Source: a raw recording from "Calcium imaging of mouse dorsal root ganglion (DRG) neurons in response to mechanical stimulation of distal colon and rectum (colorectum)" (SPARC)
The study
The authors image whole mouse DRGs (T12 to S1), ex vivo and still connected to the colorectum, while the gut is distended, sheared by fluid flow or exposed to chemicals, to characterise colorectal sensory neurons and map their locations.

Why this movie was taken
It is one of many recordings across ganglia, mice and stimuli, not chosen for what it shows. S1 ganglion, female, 18.5 weeks, zymosan group (not explained in the record). VGLUT2 sensory neurons express GCaMP6f (brighter when calcium rises); widefield. Stimulus, from the file name: mucosal shear (the record gives 20-30 ml/min); onset times not recorded. Only a small share of a ganglion's neurons serve the colon. Top: fluorescence as deposited, reduced in size. Bottom: same field, aligned, each spot's rise over baseline relative to its surroundings (black none, white 4%), lightly smoothed; it hides field-wide changes, and focus shifts, movement or debris can light it up. Rings or crescents when tissue shifts are probably dust. 175 frames, 0 to about 35 s (timing from this mouse's other recordings); one frame in 12 kept, so brief events can be missed. Scale not recorded.

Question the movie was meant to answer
Do any neurons in this ganglion change their calcium signal during the recording with mucosal shear, and if so, which, when and where?

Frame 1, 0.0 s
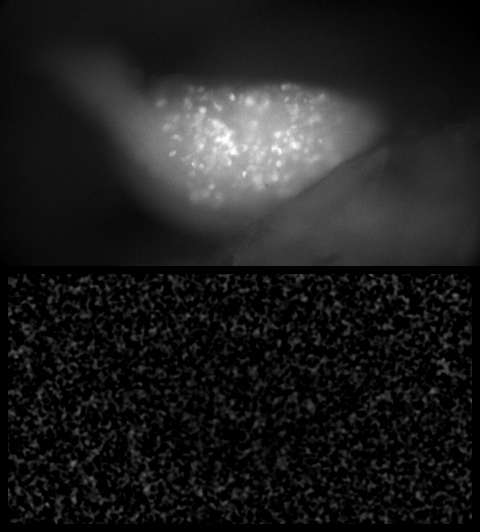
This is a sacral sensory ganglion, a packed cluster of neuron cell bodies whose T-shaped axons run out to the periphery and in to the spinal cord. The dim band tapering away from one end is probably its nerve or root. At S1, colorectal afferents are known to travel mainly in the pelvic nerve, and their endings lie in the mucosa, muscle and deeper layers. When flow shears the mucosa, sensitive endings should depolarize, through mechanically gated channels or possibly through signals from epithelial cells. Spikes then travel to the ganglion, and those that invade the soma open voltage-gated calcium channels, so GCaMP6f brightens within a fraction of a second and fades more slowly. The soma therefore reports firing that began centimetres away in the gut.

At this moment the ganglion looks quiet. Scores of VGLUT2-lineage somata are visible, densest in two central clusters, but their unequal brightness probably reflects reporter level, resting calcium and depth, so a bright cell is not necessarily a firing one. The rise-over-baseline map shows only fine grain, weaker over the ganglion than in the dim surroundings, and no soma-sized signal. Since most S1 neurons serve skin, muscle or other pelvic organs, shear should recruit few cells, if any.

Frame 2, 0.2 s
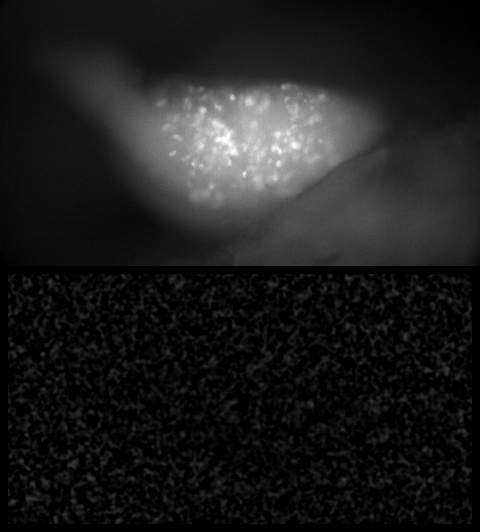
The ganglion stays at rest over this fifth of a second. The same somata shine at the same relative brightness, and the rise-over-baseline map holds only fine grain that rearranges between frames, with no soma-sized patch persisting over any neuron. The interval is long enough for GCaMP6f to begin brightening in a soma invaded by a burst of spikes, so no visible neuron appears to have started a strong burst.

The silence says little yet about shear sensitivity. Flow may not have started, and one or two spikes in a slowly firing afferent could add too little calcium to rise above the grain, especially in deeper cells blurred by overlying tissue. It does suggest that the bright central clusters owe their brightness to steady reporter signal rather than to calcium rising now, in keeping with the earlier reading.

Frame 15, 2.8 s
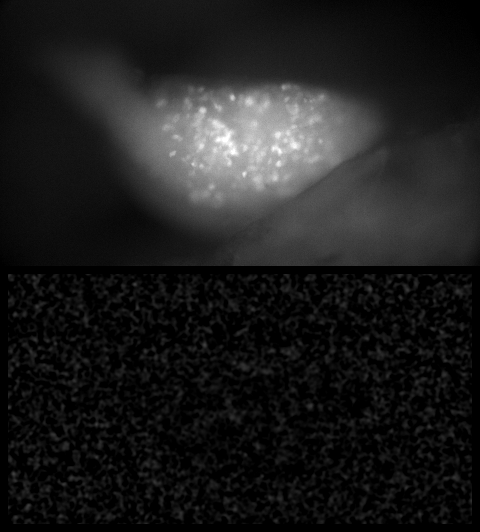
The ganglion's neurons remain quiet through the first 2.8 s. No soma brightens and holds its signal; the rise-over-baseline map carries only faint grain that reshuffles from moment to moment, no stronger over the neuron clusters than in the cell-free surroundings, and the somata keep their relative brightness.

This longer silence says more than the first fifth of a second did. A GCaMP6f transient from a burst usually takes several tenths of a second or more to fade, so a strong burst in a superficial neuron would probably have shown in at least one of the sampled moments. Sustained firing would have been harder still to miss. The visible neurons therefore seem to have little ongoing activity, as is typical of sensory neurons whose endings are not being stimulated, and any spontaneous firing that zymosan might have promoted is not evident here. Whether flow has begun is unknown, so this serves as a provisional baseline rather than evidence of shear insensitivity.

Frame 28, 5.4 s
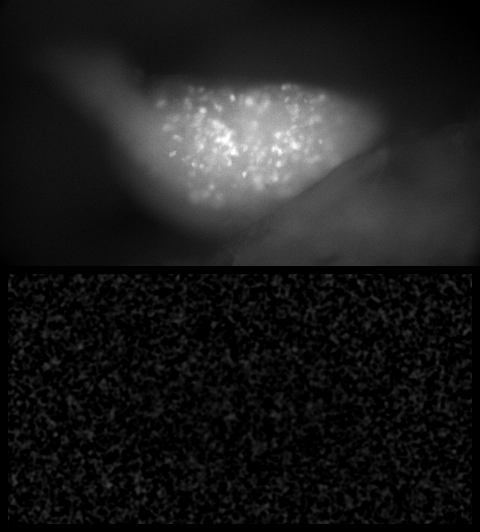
The ganglion's neurons stay at rest from 2.8 to 5.4 s. No soma brightens above its neighbours and stays bright across successive moments, and the brightest somata in the central clusters look the same at the end of the interval as at the start. The rise-over-baseline map still holds only reshuffling grain.

The moments sampled here are about half a second apart, shorter than the 1 to 2 s that GCaMP6f usually takes to return to baseline in these somata (PMC6513768). A strong burst in a superficial neuron would therefore probably have left a trace in more than one sample, although a weak response could still be lost in the grain. If flow is already running, the visible neurons are either not colorectal shear afferents or are firing too sparsely to load the soma with detectable calcium. If flow has not begun, this simply lengthens the resting baseline. The movie does not yet distinguish the two.

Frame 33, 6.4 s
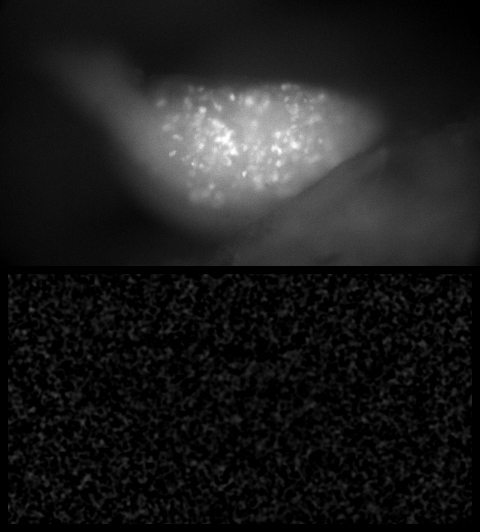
The ganglion's neurons remain at rest from 5.4 to 6.4 s. The somata keep their relative brightness, and the rise-over-baseline map shows no soma-sized signal that climbs and then fades. A faint speck at the edge of the brightest central cluster is no stronger than the surrounding grain, so it does not count as a calcium response. A thin, brief streak near 6 s lies beyond the visible somata, beside the neighbouring tissue, and more likely reflects slight movement or debris than neuronal activity.

This second was sampled every 0.2 s, short enough that a GCaMP6f transient from a burst should span more than one sample. Strong firing in a superficial neuron is therefore unlikely to have been missed, which strengthens the case for low ongoing activity. Isolated spikes and deep cells remain undetectable, and without a flow onset time the silence still cannot be read as shear insensitivity.

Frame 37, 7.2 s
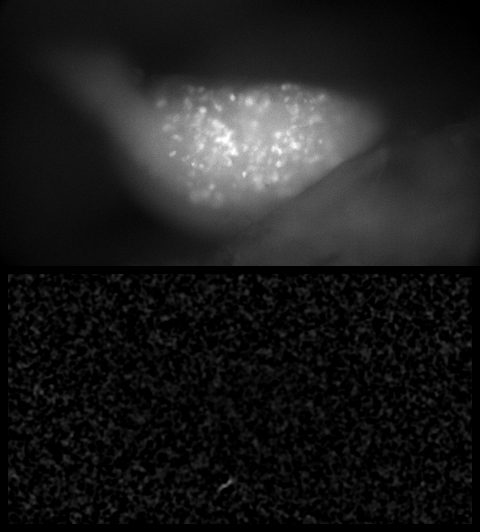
The ganglion's neurons still show no calcium response from 6.4 to 7.2 s. No soma rises above the map's grain, and the cells in both central clusters keep their relative brightness across samples 0.2 s apart.

The one real change lies outside the visible somata. A thin, curved streak at the ganglion's lower margin, where it meets the neighbouring tissue, strengthens steadily from 6.6 to 7.2 s. I called a streak here brief, but it now persists and grows. Its sliver shape does not fit a rounded soma, and a calcium rise in a buried axon would probably look more diffuse. More likely a tissue edge, connective strand or piece of debris is shifting slowly.

Such a shift could mean the preparation is being tugged, perhaps as flow begins in the attached gut, but it could equally be slow drift, so it cannot be used to date shear onset. Nothing yet shows a neuron recruited by shear.

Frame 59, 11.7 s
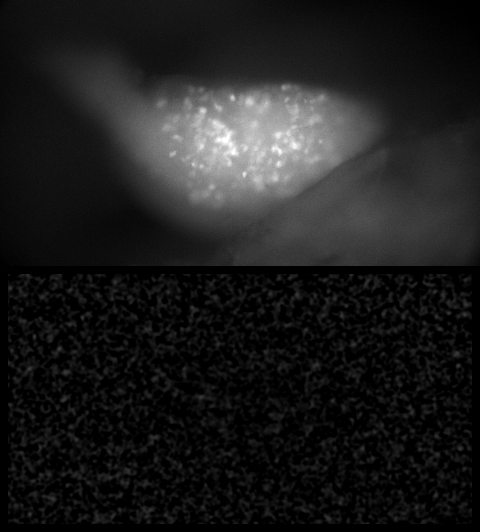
The ganglion's neurons still show no calcium response from 7.2 to 11.7 s. No soma rises above the map's grain from one sample to the next, and the cells of both central clusters keep their relative brightness. Samples here are 0.6 to 0.9 s apart, so a brief, weak transient could have slipped between them, but sustained firing in a superficial neuron should have shown.

The sliver at the ganglion's lower margin stays through 9.5 s, is barely detectable at 10.3 s and is gone by 10.9 s. It lasted several seconds without any soma brightening, which fits a tissue edge, strand or debris that shifted and then settled back or moved on. This reversal weakens my suggestion of steady slow drift. A transient tug from the gut remains possible, but nothing ties it to shear.

If flow is already running, it has not driven detectable firing in these neurons; if not, their resting baseline now spans nearly 12 s.

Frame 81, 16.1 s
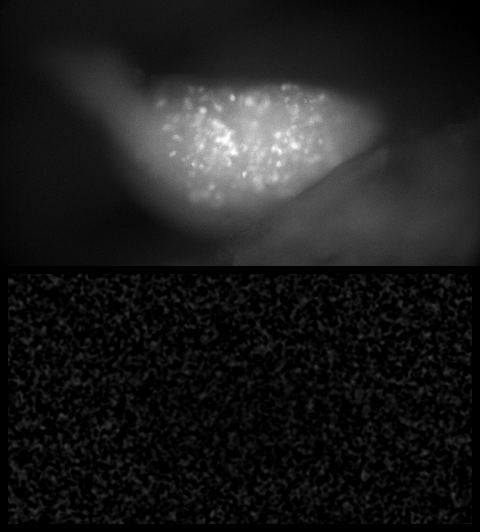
The ganglion's neurons show no secure calcium response from 11.7 to 16.1 s. The somata keep their relative brightness. One compact spot beside the brightest central cluster, on the side toward the tapering nerve, blinks at 14.7 to 15.1 s, reaching only about 1% at 14.9 s. Its place lies on the rim of a ring, probably dust, that lights up in another recording of this ganglion, so slight movement is at least as likely as a few spikes. The sliver at the lower margin does not return, and its disappearance still coincides with no neuronal change.

With samples 0.6 to 0.8 s apart, a small, fast transient could have been missed, but a superficial afferent firing steadily should have kept its soma bright across several samples. Continuous flow acting on a slowly adapting shear afferent would be expected to produce that pattern, so either flow has not begun or no such afferent is detectable among the visible neurons. An ending that fires only briefly at flow onset remains possible: colorectal mucosal afferents are generally silent at rest and answer light stroking with a brief burst (PMC6288476).

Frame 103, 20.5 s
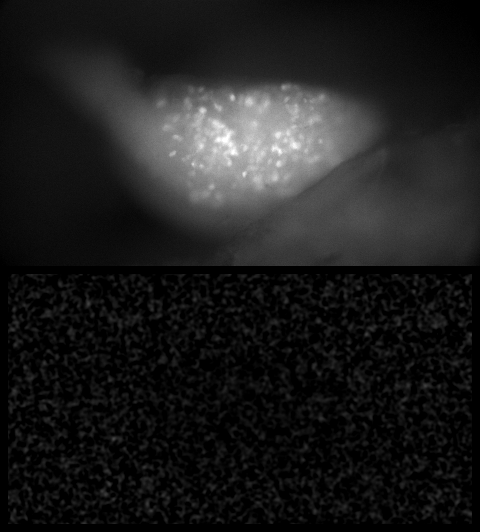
The ganglion's neurons show no secure calcium response from 16.1 to 20.5 s. The somata of both central clusters keep their relative brightness. The spot that blinked beside the brightest cluster at 14.9 s flickers again between about 16.2 and 17.9 s, but below 1% and at the rim of the probable dust ring, so it is weak evidence of firing. A faint streak appears at 19.3 to 20.1 s near the ganglion's lower margin, where the earlier sliver lay, and is gone by 20.5 s. It is thin and away from the visible somata, so slight tissue movement is more likely than firing.

The silence now spans more than 20 s, which makes sustained firing in a superficial neuron unlikely over that time. It still cannot separate absent flow from unresponsive cells. Widefield imaging also favours somata near the surface, so a colorectal afferent deeper in the ganglion could respond weakly without being detected.

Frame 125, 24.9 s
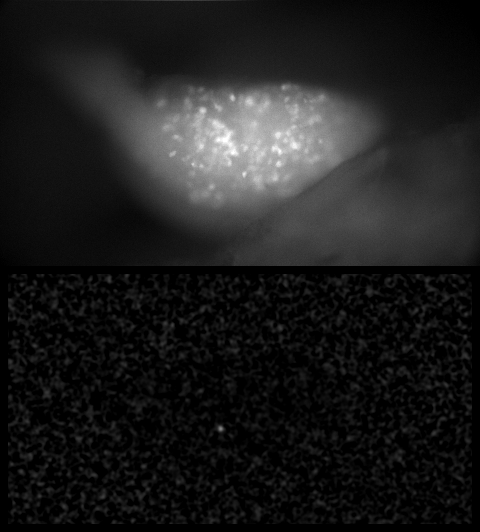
One neuron now raises its calcium, the first credible response in this recording. A compact, rounded signal emerges just beyond the edge of the brightest central cluster, on the side toward the ganglion's lower margin. It creeps up from about 23 s, stands about 1% above its earlier level by 23.7 s, then climbs faster to about 3% at 24.3 s and is still there at 24.9 s, while the other visible somata stay flat. It stays in place to within a small fraction of a soma's width, which sets it apart from the earlier slivers.

No bright soma stands out there in the raw fluorescence, so the cell is probably dim or partly buried, and blurred light from its neighbours dilutes the rise. In this preparation one spike usually adds more than 3% and fades within 1 to 2 s (PMC6513768), so a slow start followed by a faster climb over more than a second suggests several spikes, with calcium entering faster than the soma clears it. Recruitment of a single cell would fit a sparse colorectal afferent excited by shear, but spontaneous firing remains possible, and the unknown flow onset prevents a firm link.

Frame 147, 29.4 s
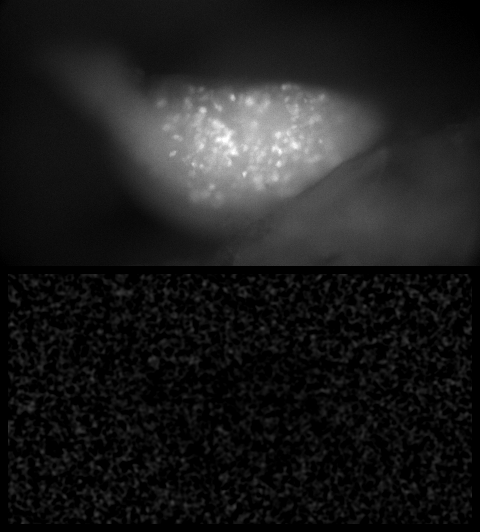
The responding neuron clears most of its calcium, then reloads. Its signal holds near 3% until about 25.9 s and falls to about 1% by 26.8 s, roughly as fast as it rose. Before reaching baseline it climbs again to about 2% at 27.4 to 27.8 s, dips at 28.2 s and shows a third, weaker hump from 28.4 to 29.0 s. About 1% remains at 29.4 s. All three humps lie at the same fixed place, which makes a drifting particle unlikely.

The soma therefore probably received a first volley lasting long enough to hold a plateau of about 1.5 s, then at least one further, smaller volley. The second hump came while the tissue was still and is fairly secure. The third follows a slight jolt of the whole ganglion at 28.2 s, so it is less certain.

No other soma responds convincingly. Repeated, shrinking volleys could come from an adapting colorectal ending under uneven flow, or from spontaneous bursting. Without a flow onset, the cause stays open.

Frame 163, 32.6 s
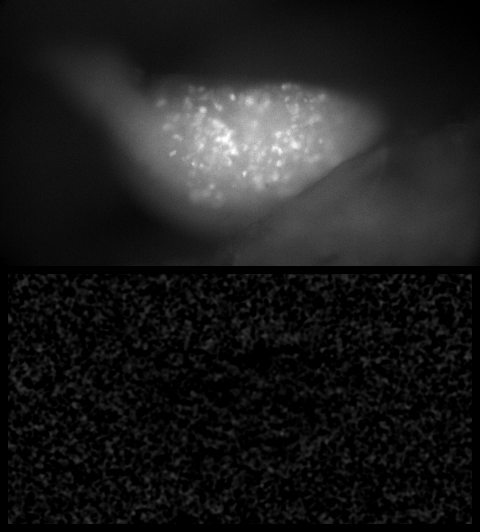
The responding neuron returns to rest. The last of its signal fades from about 1% at 29.4 s to the grain by 30.2 to 30.6 s, so its activity lasted about 7 s in all. The final fade fits pumps and buffers clearing calcium once spikes stop arriving.

A weak, compact signal then appears at the edge of the brightest central cluster, clearest at 31.6 s and gone by 32.6 s. It reaches only about 1%, little more than the chance dips elsewhere in the ganglion, so it is not a secure response. It cannot be the same soma firing again, because it lies several soma widths from the responder, which is at baseline at that moment. A few spikes in another cell, or noise at a bright cell edge, would both fit.

The rest of the ganglion stays quiet. A thin streak returns briefly at the lower margin at about 30.0 s, again probably moving tissue. Sparse activity in one cell still fits either an adapting shear afferent or spontaneous firing.

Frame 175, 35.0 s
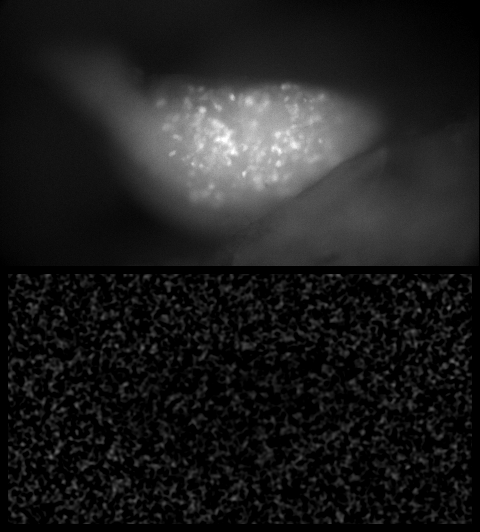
The ganglion's neurons are quiet again from 32.6 to 35.0 s. The responding neuron stays near baseline, and no other soma shows a persistent rise. The grain strengthens at 35.0 s, but equally over cell-free surroundings, so it is noise rather than neuronal recruitment.

Over the whole recording, one neuron beside the brightest central cluster gives the only credible calcium response: a rise from about 23 s, a plateau until 25.9 s, a smaller second hump at 27.6 s, a less certain third near 28.8 s, and rest by about 30.5 s. The spots at 14.9 and 31.6 s are too weak to count. The return to rest shows that no visible neuron was driven continuously to the end. That pattern suits a sparse, adapting colorectal afferent, but also a cell that fired spontaneously or serves another target. Without a flow onset time or repeated trials, the movie cannot establish that shear caused the response, nor that the silent neurons are insensitive to it.

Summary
This sacral ganglion holds the cell bodies of VGLUT2-lineage sensory neurons. When an ending in the periphery is excited, spikes travel to the ganglion; those invading the soma admit calcium, and GCaMP6f brightens. Somata differed in steady brightness throughout, probably reflecting reporter level, resting calcium and depth rather than firing.

From 0 to about 23 s no neuron gave a secure response. One neuron beside the brightest central cluster then brightened from about 23.1 s, reached about 3% over its surroundings by 24.3 s (about 2% on the smoothed map), held until 25.9 s and fell to about 1% by 26.8 s. It rose again to about 2% at 27.4 to 27.8 s and more weakly at 28.4 to 29.0 s, and was at rest by about 30.5 s. This fits a volley of spikes followed by one or two smaller ones. Slivers at the lower margin, clearest from 6.8 to 9.5 s, were probably a shifting strand or edge: the same line lights up in another recording of this ganglion.

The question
The movie answers this partly. One neuron, just beyond the brightest central cluster toward the ganglion's lower margin, raised its calcium for about 7 s, from about 23 to 30.5 s, against a flat baseline before and after. The second hump is fairly secure; the third follows a slight tissue jolt at 28.2 s and is less so. No other visible neuron responded convincingly. Spots at 14.9 s (flickering again from 16.2 to 17.9 s) and at 31.6 s stayed near or below 1% and at places other than the responder; the first lies on the rim of a probable dust ring.

Whether shear caused the activity cannot be settled, because flow onset is unknown and there is one trial. Two comparisons favour it without proving it. At the same place in this ganglion's recording labelled as probable distension, nothing rose beyond noise. In a shear recording from an L1 ganglion of another mouse, three somata gave staggered rises, two of them with several humps over seconds. Brief, weak or deep responses, and any shared field-wide change, could have been missed.

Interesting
First, the responder fired in shrinking volleys in the shear recording and was silent in the one labelled as distension. That is the profile of a mucosal afferent, a class that made up about a fifth of S1 colorectal neurons in this preparation (PMC6513768) and is generally silent at rest (PMC6288476). I am confident of the first rise, fairly sure of the second hump and unsure of the class. Repeated timed flow steps, a no-flow control and distension of the same cell would test it.

Second, no conspicuously bright soma marks the responder, so resting brightness did not predict activity. The cell may be dim, low in reporter or partly buried; confidence is low from one cell. Confocal imaging, with retrograde tracing from the colorectum, would test depth and target.

Third, one soma at the outer side of the second cluster faded by about 1.1% relative to its surroundings, against a median of 0.2% for 56 somata. This could be faster bleaching or a slow fall in resting calcium; it is not a response in either case. A calcium-insensitive reference dye would separate the two.

Fourth, visible neurons showed little ongoing activity despite the zymosan grouping. Any sensitization may be absent, confined to evoked responses or carried by unseen cells. The quiet is fairly secure for strong firing in superficial neurons, but its link to zymosan is not. Longer unstimulated recordings beside controls would test it.

